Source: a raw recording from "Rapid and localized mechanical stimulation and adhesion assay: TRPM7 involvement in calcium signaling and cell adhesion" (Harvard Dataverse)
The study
The authors vibrate a soft gel beside human umbilical vein endothelial cells (HUVECs) with a glass probe and measure calcium. One series varies gel coating; the other compares siRNA against the ion channel TRPM7 with non-targeting siRNA.

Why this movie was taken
It is one of many single-field recordings collected to compare conditions, not chosen for what it shows. This field had TRPM7 siRNA two days earlier, on fibronectin-coated 20 kPa polyacrylamide at 37 C. Left: DIC. Right: same field, YPet/ECFP ratio of the Cameleon sensor (higher = more calcium), log scale: blue <=1.5, cyan 2.0, green 2.7, yellow 3.7, red >=5. Brightness follows sensor fluorescence; colour in dim areas is unreliable. 40x widefield, pixel size about 0.4 um (inferred). 18 frames, unevenly spaced: 0, 30, 60, 90, 120, 225, 231, 237, 243, 249, 256, 286, 316, 346, 376, 406, 436, 466 s. The stimulus (about 207 Hz, probe 6 um from the cell edge, then lifted) fell between frames 5 and 6; it was not filmed and the probe position is not logged. Fluorescence is smoothed and background-subtracted; no bleach or drift correction.

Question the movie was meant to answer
Does the calcium ratio in this cell differ before and after the vibration, and if so where and for how long?

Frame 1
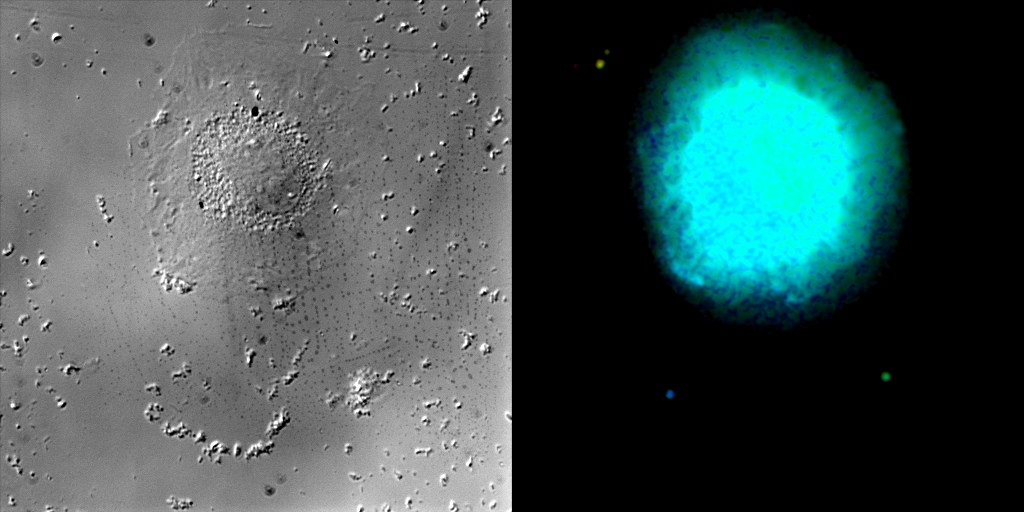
A single, well-spread endothelial cell sits here at rest, before any vibration. Its thick centre, packed with granules and vesicles around the nucleus, thins into a flat lamella that grips the fibronectin-coated gel, probably through integrin adhesions. Endothelial cells hold cytosolic calcium near 100 nM, far below the level outside, by pumping it out across the plasma membrane and into the ER. Opening membrane channels, or IP3 receptors on the ER, lets calcium rise within seconds, and the pumps then restore it. TRPM7, a calcium- and magnesium-permeable channel fused to a kinase, is a candidate force-responsive entry route. The siRNA should have depleted it, though this field cannot show how completely. Vibrating the gel will test whether force reaching the adhesions still raises calcium.

Cameleon reports a ratio of roughly 2 across the cell body, without a hot spot or wave, which fits a resting cell, although an uncalibrated ratio gives no concentration. The ratio is marginally higher over and beside the nuclear region, a difference too small to call a calcium gradient. The sensor is brightest where the cell is thick, so brightness mainly tracks cell depth. In the thin margin the signal is too weak for its mottled ratio to be read as local calcium activity.

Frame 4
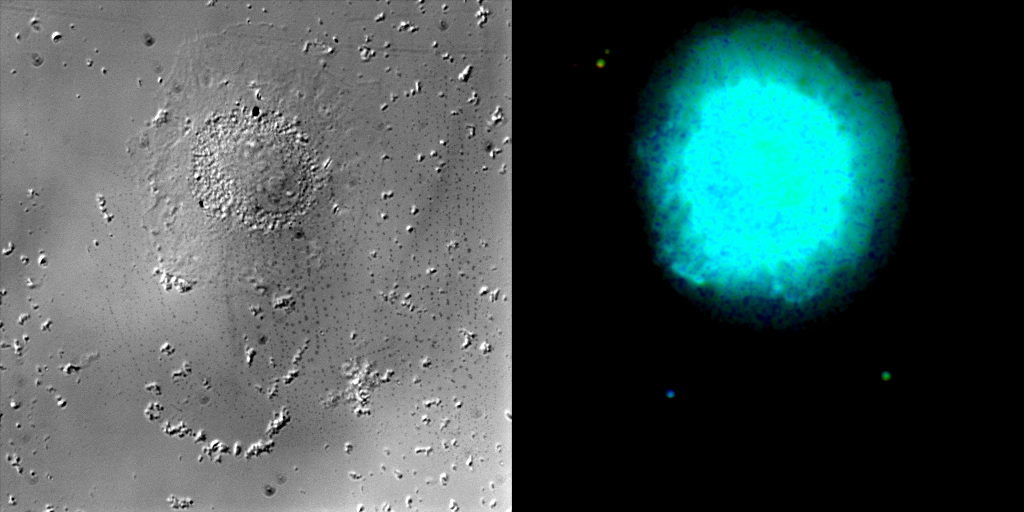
The cell holds its calcium steady through this baseline, with leak into the cytosol apparently matched by pumping at the plasma membrane and ER. Cameleon stays near a ratio of 2 in all four samples, and the slightly higher ratio over the nucleus stays in place without spreading. Its persistence suggests a fixed property, such as a different sensor environment or background, rather than a calcium signal. These samples are about 30 s apart (this one was taken at 90 s), so a transient lasting a few seconds could be missed, but no sustained rise or slow oscillation appears.

The margin is less still. One corner of the far lamella draws back by about 1 um, and its border thickens into a sharper line, as when actomyosin tension slightly exceeds actin assembly and adhesion at an edge. Background sharpness hardly changes, so focus does not account for it. The withdrawal is slow and goes on without a detectable cell-wide calcium change. That gives a stable calcium reference for the vibration still to come, though not a motionless cell.

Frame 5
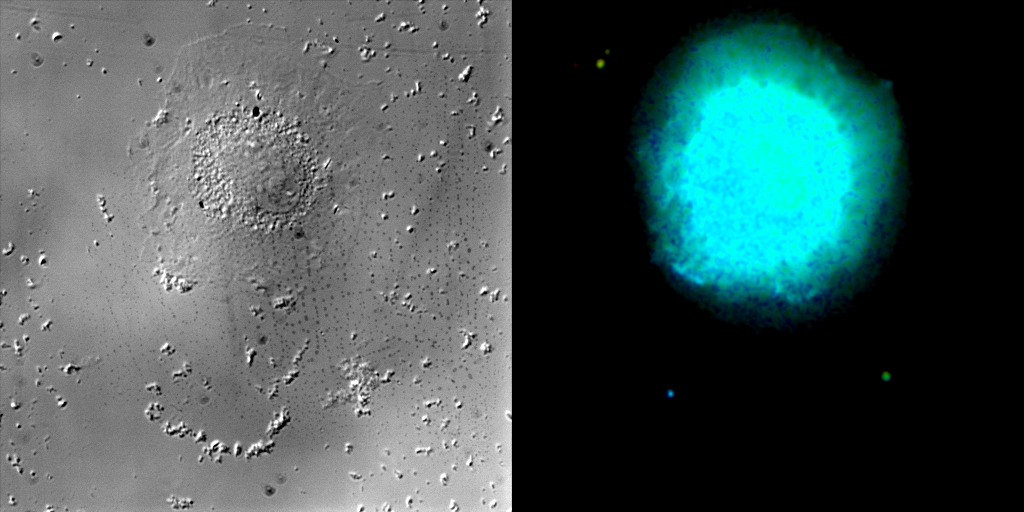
The cell reaches the end of its baseline still at rest, with calcium entry and removal apparently balanced. In this fifth and last pre-vibration sample (taken at 120 s), Cameleon again reads near 2 across the body, with the slightly higher patch over the nucleus unmoved. The flank opposite that patch reads a trace lower, but a shift this small is within the sample-to-sample flicker and does not show calcium falling.

The far lamella continues to retreat at one corner. Its border has moved in by about 2 um since the start and now stands out in DIC as a sharper, continuous rim with fine spikes beyond it, which look like retraction fibres still held by adhesions. Elsewhere the outline holds. The probe has not yet acted, so this retraction is the cell's own.

Steady calcium here cannot tell us whether TRPM7 was depleted, since other channels and pumps could hold the same resting level. The vibration falls in the unfilmed gap before the next sample, at 225 s, so a brief response could be over before we see the cell again.

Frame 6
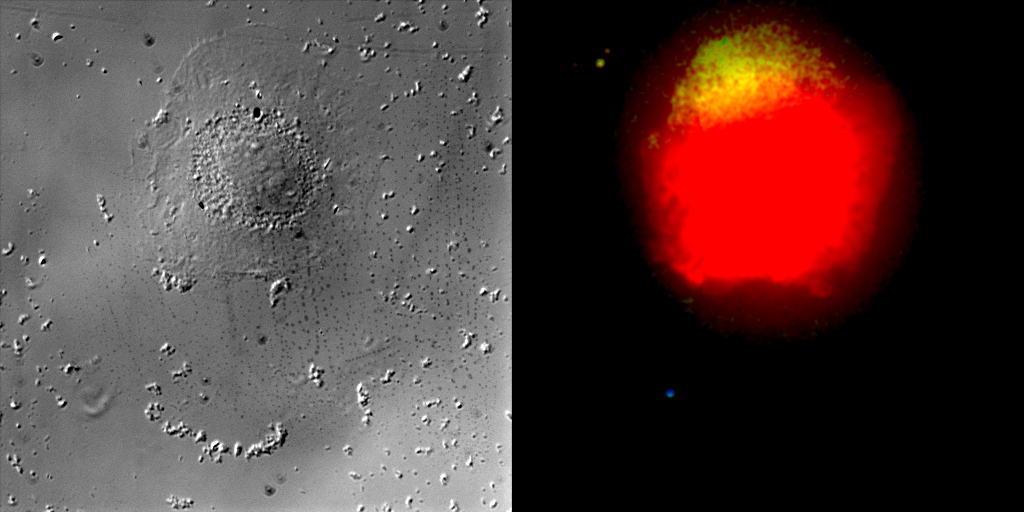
The cell has gone from rest to a massive rise in cytosolic calcium. In this first post-vibration sample (225 s), Cameleon reads at or above 5 through the body and most of the margin, against about 2 before. The colour scale saturates there, hiding any gradient inside. The far lamella reads only about 4, falling outward from an oblique boundary: a wave caught before finishing its crossing, a weaker rise, or recovery starting there; one frame cannot tell.

The cell has also lost ground at its edges. Next to the high-calcium end a rounded, thin margin has become a straight, ridged border, and debris on it lies about 7 um further in. Particles on the gel beyond have been shifted or cleared, so the probe probably worked there. Detached adhesions, contraction or a direct push could explain this. The far corner has drawn back a further 3 um or so, faster than during baseline, which fits added contractile tension.

Entry at the stimulated edge, amplified by ER release, is the likely source: in HUVECs vibrated similarly, chelating outside calcium abolished most responses, and emptying ER stores or blocking phospholipase C made most of them local (PMC3203865). With an edge this disturbed, a membrane tear could also admit calcium. TRPM7 siRNA has not abolished the response, but residual TRPM7 may remain.

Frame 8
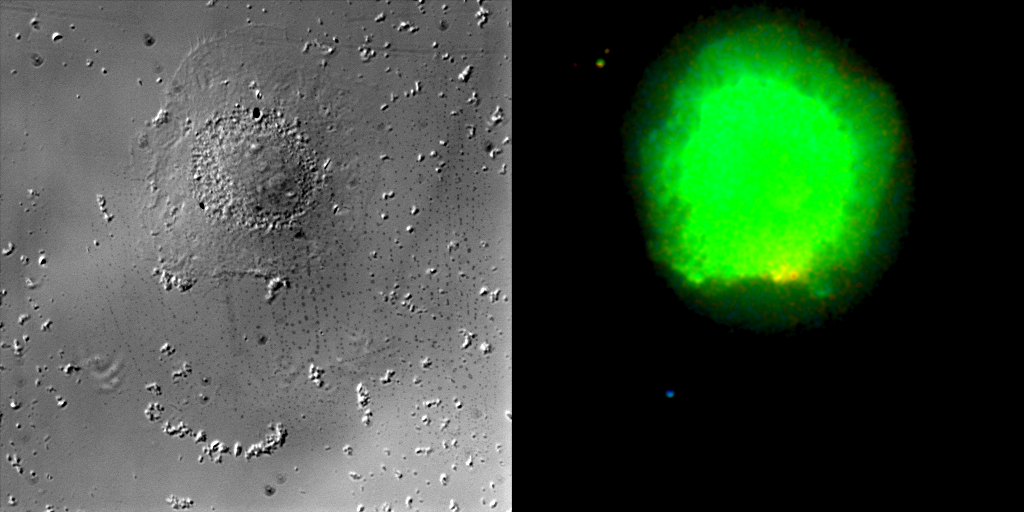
The endothelial cell is clearing its calcium load within seconds, with removal now outpacing entry and release. By 231 s, Cameleon grades from about 3.4 in the far lamella to near 5 at the edge on the presumed probe side. By 237 s the body reads about 2.6 in the far half and up to 3.0 near the probe side, still above the resting value near 2. Plasma-membrane and ER pumps probably do most of this, helped by mitochondria.

The far end falls rather than catching up, so the oblique boundary at 225 s was more likely recovery already under way there, or a weaker rise, than a wave still arriving. The gradient toward the probe side fits a stimulus that entered or lasted longest there.

A small focus at the probe-side edge stays near 4, beside the debris carried in with the retracted margin. It probably marks lingering entry through channels or a small resealing membrane lesion, though slower local removal is possible. The quick recovery argues against a large open tear but not against a small one, since laser wounds in HUVECs reseal within about 30 s (PMC10161044). The edge itself does not spring back; it stays straight and drawn in. None of this says whether TRPM7 depletion changed the response.

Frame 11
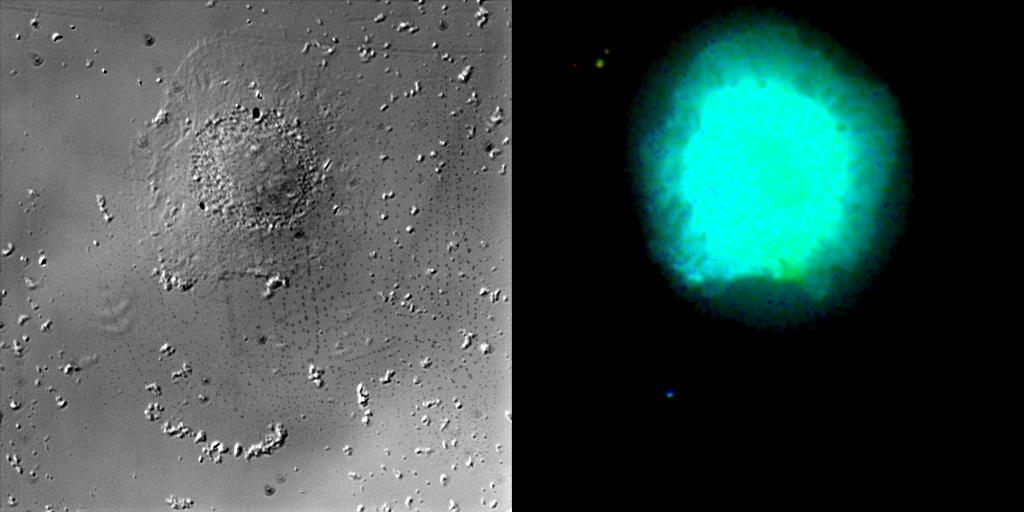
The endothelial cell has brought its bulk calcium almost back to rest. From 237 to 256 s, Cameleon across the body falls from about 2.7 to 2.3, then 2.2, then 2.1. The excess over rest shrinks by a nearly constant fraction per step, about e-fold every 7 to 8 s, as expected when plasma-membrane and ER pumps remove calcium in proportion to what is left, although the sensor's nonlinear response also shapes the curve. The faint excess over the nucleus, present at baseline, stands out again, supporting its reading as a fixed property rather than a signal.

The probe-side focus loses most of its excess by 243 s, then lingers near 2.5 in a small patch at the edge. It was absent before vibration, so a weak local leak probably persists there, through still-active channels or an incompletely resealed membrane; slower local removal remains possible. Its calcium no longer visibly raises the rest of the cell, suggesting that pumping and buffering contain it.

The retracted shape outlasts the calcium. The probe-side border remains straight and ridged, and the far corner stays drawn back with its spikes outside it, so neither edge has begun to regain lost ground.

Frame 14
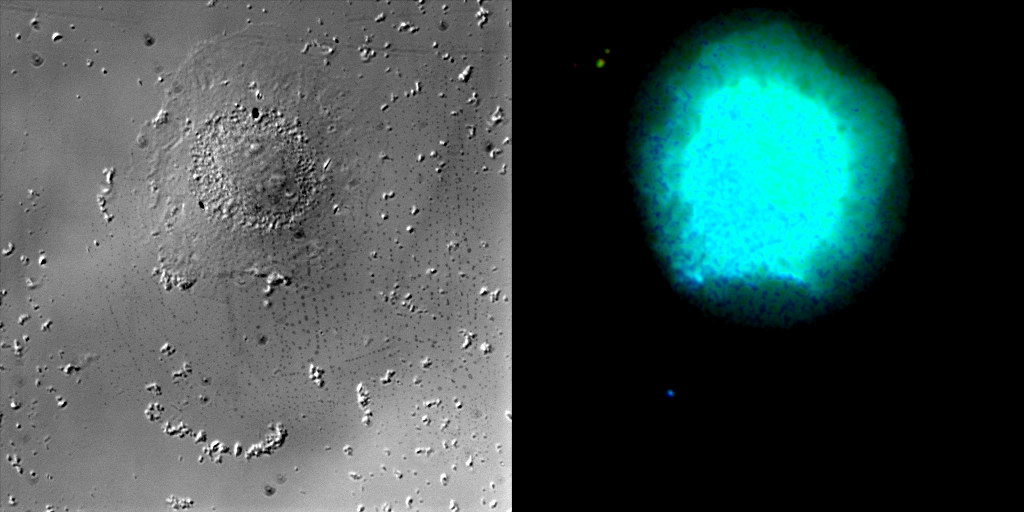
The endothelial cell has now shut down its last local calcium excess. The probe-side patch, near 2.5 at 256 s, is only a trace at 286 s and matches its surroundings by 316 s, while Cameleon reads close to 2 across the body. So the leak probably closed within about a minute, through channel closure or membrane resealing; its time course does not separate these, and slower local clearance could also end this way.

A small residue, a few hundredths of a ratio unit over the body, is left at 286 and 316 s and is gone by 346 s. The probe-side half then reads a trace lower than the rest, but it did so before vibration too, and on average it has only come back to its own resting value. Calcium has therefore returned to baseline with no clear undershoot; the lower values along the very edge come with a focus change.

At the far corner the cell starts to move outward again. From 316 s a thin, faint sheet appears beyond the thickened border that had withdrawn, most likely actin-driven lamellipodium forming once calcium is low. The probe-side edge shows no such recovery, and no second calcium rise appears in these 30 s samples.

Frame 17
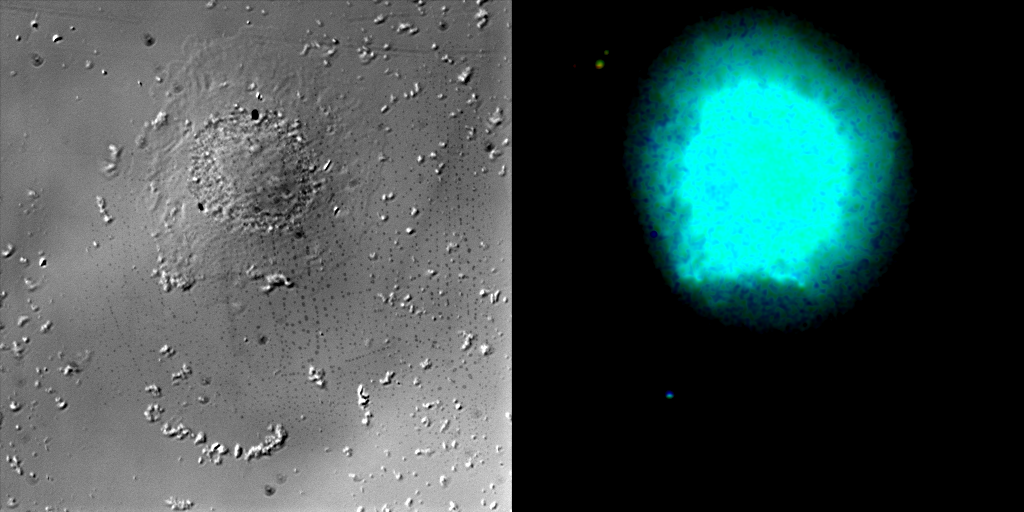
The endothelial cell holds its resting calcium level and spreads again at its far corner. Cameleon stays near 2 through 376, 406 and 436 s, within a few hundredths of its pre-vibration value, with the faint nuclear excess still in place. The probe-side half rises by only that much after 346 s, no more than the baseline flicker plus a focus change could give, so neither a pump undershoot nor a fresh calcium entry needs to be invoked. The probe-side rim turns slightly high at 436 s just as the whole field shifts in focus, more like an optical effect than a renewed leak.

The clear activity is in the far lamella. Thin, rounded sheets push out past the thickened border left by the earlier withdrawal; by 436 s the new leading edge lies roughly 4 um beyond it, with the old border remaining inside as a ridge. The sensor's outer limit moves out there as well, so this is cytoplasm advancing and not only sharper contrast. Actin assembly probably drives it, and it proceeds without a detectable calcium signal. The border facing the probe stays drawn in. No second calcium rise appears about 3.5 minutes after the peak sample.

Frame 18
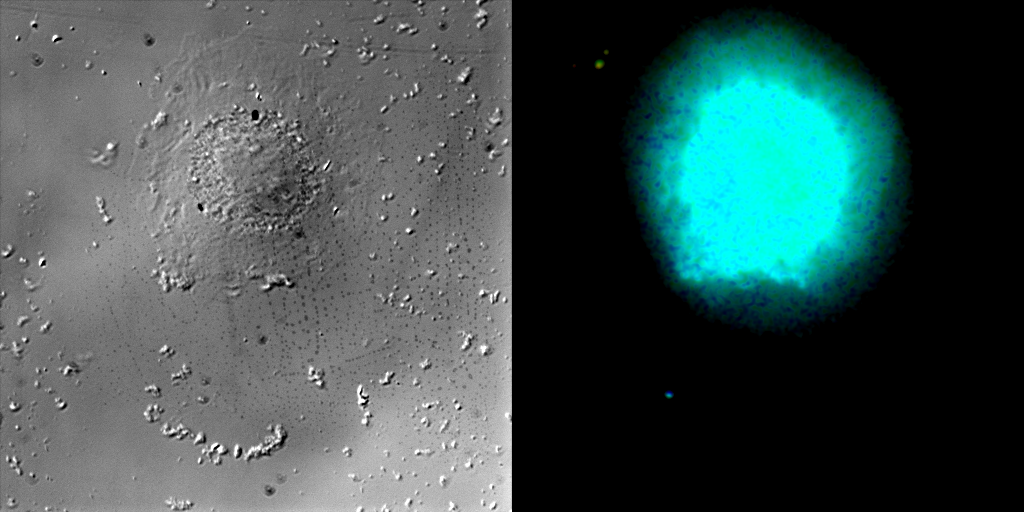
The endothelial cell ends the recording at rest, with calcium leak and removal balanced again. Cameleon holds near 2 across the body at 466 s, with the faint nuclear excess still in place. The slightly raised rim on the presumed probe side has mostly faded without spreading inward, so a renewed leak there is unlikely.

The movie therefore shows one large, reversible rise: from about 2 to at least 5 through most of the cell, largely cleared within 31 s of the first post-vibration sample, with a probe-side remnant gone by 316 s. The onset and true peak fell in the unfilmed gap. Restored calcium balance argues against lasting membrane damage, but does not identify the entry route. Whether TRPM7 depletion weakened the response needs the control cells.

The shape recovers unevenly. At the far corner the new lamellipodium has advanced about 5 um past the withdrawn border, back to roughly where the edge stood just before vibration, with no accompanying calcium change. The border facing the probe is still straight and several micrometres inside its old line, so adhesion or edge cytoskeleton lost there has not been rebuilt in four minutes, although the cell can clearly extend elsewhere.

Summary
An endothelial cell keeps cytosolic calcium low by pumping it out and into the ER; entry channels or ER release can raise it within seconds. From 0 to 120 s this cell rested, with Cameleon near 2, while one corner of its far lamella slowly withdrew about 2 um. At 225 s, the first sample after vibration, the ratio was at or above 5 through most of the cell and about 4 in the far lamella. Entry amplified by ER release probably fed the rise, as reported for similarly vibrated HUVECs (PMC3203865), though a membrane tear could contribute. Removal then dominated: the body read about 2.7 at 237 s and 2.1 by 256 s, its excess falling e-fold every 7 to 8 s, with the far lamella ahead. A probe-side focus lingered near 4 at 237 s and matched its surroundings by 316 s. Calcium was at its resting value by 346 s and stayed within a few hundredths of it to 466 s. Across the vibration gap the probe-side edge drew in by about 7 um and the far corner by about 3 um more; only the far corner spread again, from about 316 s.

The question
Partly answered. The ratio clearly differs: about 2 in all five samples to 120 s, against at least 5 through most of the cell at 225 s. The rise was cell-wide, weaker or already recovering in the far lamella. Most had cleared by 237 s and the body was near rest by 256 s; the probe-side focus outlasted it, fading between 286 and 316 s. Onset, origin, true peak and total duration are lost in the 120 to 225 s gap and the saturated scale. Vibration is the likely cause, but probe placement or lifting also fell in that gap, and two other cells of the dataset, one per siRNA, showed rises away from any logged stimulus. Two non-targeting cells responded clearly (about 2.2 to 3.7 and 3.4 to 4.5), while two other TRPM7 siRNA cells barely did (rises under 0.1 in the cell median); a third sat at the floor of the scale. This cell is therefore the strong responder among the knockdown cells examined, perhaps through incomplete depletion or a harder mechanical hit; so few cells cannot show what TRPM7 does.

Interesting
First, the probe-side edge is rounded at 120 s but straight and drawn inward at 225 s, and remains so at 466 s. Adhesions may have detached, calcium-driven actomyosin contraction may have pulled the edge in, or the probe may have displaced it. I am fairly sure of the shape change, not its cause. Filming vibration with labelled paxillin and membrane, with and without a myosin inhibitor, would help.

Second, the lingering calcium focus lies at one end of this edge, beside adherent debris. It could mark a resealing lesion or clustered open channels; the roughly 30 s resealing seen in wounded HUVECs (PMC10161044) is compatible with a small lesion. The location is clear, the mechanism a guess. Propidium iodide entry during vibration would indicate a tear; channel blockers would test the alternative.

Third, the far corner withdraws slowly before vibration, further across the gap, then sends out new lamellipodium that regains its 120 s position by 466 s. I am confident of the reversal, but one cell cannot tie it to the calcium pulse, since withdrawal had already begun. Labelled actin in vibrated and unvibrated cells, with calcium chelated or not, would test whether the pulse resets the edge.

